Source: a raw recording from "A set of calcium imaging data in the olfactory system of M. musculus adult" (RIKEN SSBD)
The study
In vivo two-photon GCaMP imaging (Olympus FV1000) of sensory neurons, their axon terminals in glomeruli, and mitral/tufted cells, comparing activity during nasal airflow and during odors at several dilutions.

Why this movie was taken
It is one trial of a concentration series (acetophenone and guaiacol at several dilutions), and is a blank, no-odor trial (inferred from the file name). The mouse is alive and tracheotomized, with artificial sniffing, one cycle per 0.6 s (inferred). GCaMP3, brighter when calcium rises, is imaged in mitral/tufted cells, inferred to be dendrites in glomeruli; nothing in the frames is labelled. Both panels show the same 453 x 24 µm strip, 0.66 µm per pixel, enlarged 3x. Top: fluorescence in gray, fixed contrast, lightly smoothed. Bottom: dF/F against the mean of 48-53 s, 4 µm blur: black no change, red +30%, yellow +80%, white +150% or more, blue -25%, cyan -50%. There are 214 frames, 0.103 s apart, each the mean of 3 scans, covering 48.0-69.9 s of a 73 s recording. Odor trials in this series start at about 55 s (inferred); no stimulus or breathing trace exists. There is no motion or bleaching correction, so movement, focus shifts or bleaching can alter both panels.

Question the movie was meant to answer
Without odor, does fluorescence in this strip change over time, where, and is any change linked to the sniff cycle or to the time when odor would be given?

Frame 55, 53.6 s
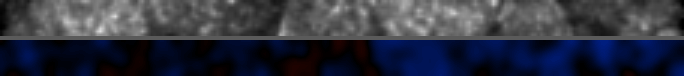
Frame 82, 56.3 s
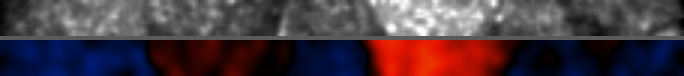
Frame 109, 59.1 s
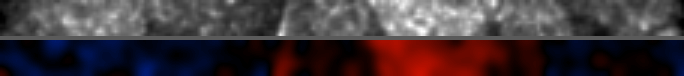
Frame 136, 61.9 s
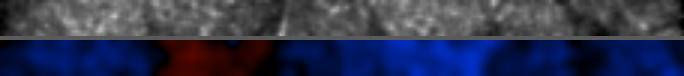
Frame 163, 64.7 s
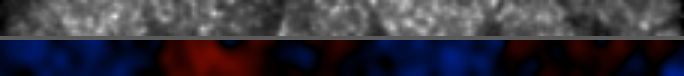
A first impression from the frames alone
One glomerulus gives an odor-like response in a trial labelled as blank. Frames show its inferred mitral/tufted tufts jumping within two frames at about 55.4 s. They peak at 44% and 50% above their mean, then decline over successive sniffs (39, 31, 22, 22, 17, 15, 15, 13, 10%). Immediate neighbours show no matching sustained rise, and the mottling stays in place. The onset falls within a sniff or so of the inferred odor onset. Inference: this receptor channel detects something delivered on blank trials, such as a valve-linked flow change, solvent or line vapour. Residual acetophenone or guaiacol fits poorly with the other trials compared in the notes. If it repeats, blank subtraction in this series would remove or distort real activity in this glomerulus.

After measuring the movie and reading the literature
One glomerulus answers a no-odor trial
In the one mouse trial labelled as having no odor, a single ball of smell-processing nerve branches lit up strongly with the first sniff after odor would normally be switched on, so something other than the test odors was probably reaching the nose, but what it was could not be tested.

The tests that would settle the cause were not possible: no second blank, no solvent-only or flow-only trial, no vapour or pressure trace. What follows rests on one blank trial and four odor trials from one mouse.

The event is real. In the blank, one large central glomerulus brightens from 55.24 s, fills its borders, peaks within two sniffs and decays over about six. It reaches 24 baseline SD above the fitted sniff rhythm. Its texture stays in place and its main neighbours do not follow. A step down near 62 s was missed by the first reader. Averaging, blur or excerpting could not make a signal with these borders. A weak rise in a bright sliver elsewhere may be a sub-pixel shift, and I do not count it.

What drives it is untested. Leftover test odor fits poorly: acetophenone (2 of 2 trials) strongly excites the right-hand glomeruli and suppresses this one; guaiacol (2 of 2) excites the second glomerulus by about 80%; neither moves comparably in the blank. Much lower doses remain possible. Chance is unlikely: no such rise occurs in the 7 s before 55 s in 5 of 5 trials.

This glomerulus is excited early in 4 of 4 odor trials, by 0.34-0.39 in three and 0.15 in guaiacol 1:8100. This is its own signal: in acetophenone 1:300 it rises across its whole width before its neighbour does. In 5 of 5 trials onset lies within about 0.11 s of the trough predicted by the sniff rhythm (permutation p = 0.017, n = 5), consistent with inhalation gating. One reading is a shared drive from the delivery line, masked by odor-evoked inhibition. That is inference. Against it, the excitation differs fourfold between trials and is weakest for dilute guaiacol, where masking should be least if inhibition scales with dose; each odor may excite the glomerulus itself.

Inhaled vapour is favoured over a flow change, because one glomerulus responds and its sniff oscillation does not grow, but a receptor-specific mechanical response is not excluded. The claim about blank subtraction is conditional on other blanks repeating the event.

The likely source paper could not be read, so whether it plots this trial is unknown. The nearest paper opened, PMC6597857, reports sparse tufted-cell responses to clean air and incomplete odor clearance; PMC9352350 describes high glomerular sensitivity and contamination precautions. This makes the event a new case of a known kind: chiefly a caution about this blank, with a modest circuit hint.

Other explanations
1. Residual acetophenone, about 3%. In 2 of 2 acetophenone trials region R rises 2.7-2.9 and RR 1.1-1.2, and this glomerulus falls to about -0.5; in the blank R is -0.03 and RR -0.10. Early strip correlation -0.26, -0.27. Much lower doses untested; the brief early excitation in both trials keeps a trace dose possible.
2. Residual guaiacol, about 5%. In 2 of 2 guaiacol trials G2 rises about 0.8; in the blank +0.04. Early correlation 0.06 and -0.13, but the blank's sustained pattern correlates 0.38 and 0.22 with the early guaiacol patterns. Lower doses untested.
3. Valve-linked flow or pressure change, about 25%. For: sniff-modulated fluorescence in all 7 regions shows airflow-related input is general. Against: only this glomerulus clearly responds; its sniff amplitude stays 0.19-0.20 during the event. A receptor-specific mechanical response is not excluded.
4. Solvent or line vapour or another contaminating odorant, about 60%. For: glomerulus specificity, sniff-phase onset, decay, offset undershoot. Against: no direct test.
5. Spontaneous burst, about 7%. Against: none in 7 s of baseline in 5 of 5 trials, and onset and offset fit the odor window. For: one blank only.
6. Mislabelled trial ('blank' is inferred from the file name): not excluded, but the pattern matches none of the 4 odor trials opened.
7. Motion, focus, bleaching, processing: below 1% for the main event.

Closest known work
Nearest opened: PMC6597857. 9.5% (22/231) of superficial tufted cells and 0/89 mitral cells respond to inhaled clean air; small post-odor transients attributed to incomplete odor clearance. Same: sparse odor-free output responses, residue explanation. Differs: not locked to line switching, not one whole glomerulus in a blank.
PMC13116878 (opened): basal glomerular activity depends on airflow and slightly on ambient odor; cites airflow responses in about 50% of OSN-axon glomeruli and mitral dendrites of 80%. Differs: steady map, awake mice.
PMC9352350 (opened): blank and solvent controls in the response matrix; most odorants effective at picomolar-nanomolar levels in one or few glomeruli; precautions against adsorption and inter-trial contamination. Differs: widefield and two-photon sensory input; no such event in passages read.
PMC7378796 (opened) and PMC6397952 (opened): flow matching or flushing against tactile, pressure or contamination effects. PMC7335155 (opened): blanks used as a noise distribution. PMC8691435 (opened): clean-air responses in most honey bee glomeruli imaged. PMC11908152, PMC7073388 (opened): olfactometer methods only.
Left as new: one glomerulus with a line-timed response in one blank, plus its early excitation in 4 of 4 odor trials. Only passages, not whole papers, were read.

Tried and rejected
Motion, focus, bleaching and whole-field light: rejected for the main event. Spill from neighbouring glomeruli as the source of the early odor-trial excitation: rejected, flat across the glomerulus and, in Acp300, ahead of the neighbour. Residual test odor near the tested doses: rejected by strip pattern. Larger sniff oscillation: rejected. The sliver at x 276-288 as a second responder: withdrawn, a sub-pixel shift can explain much of it. Another blank: a guessed file name was not in the list. Measured and unfavourable or neutral: farL drifts to -0.15 and RR to about -0.10 during the event, cause unknown; region R has bumps near 57.4 s that are not explained.

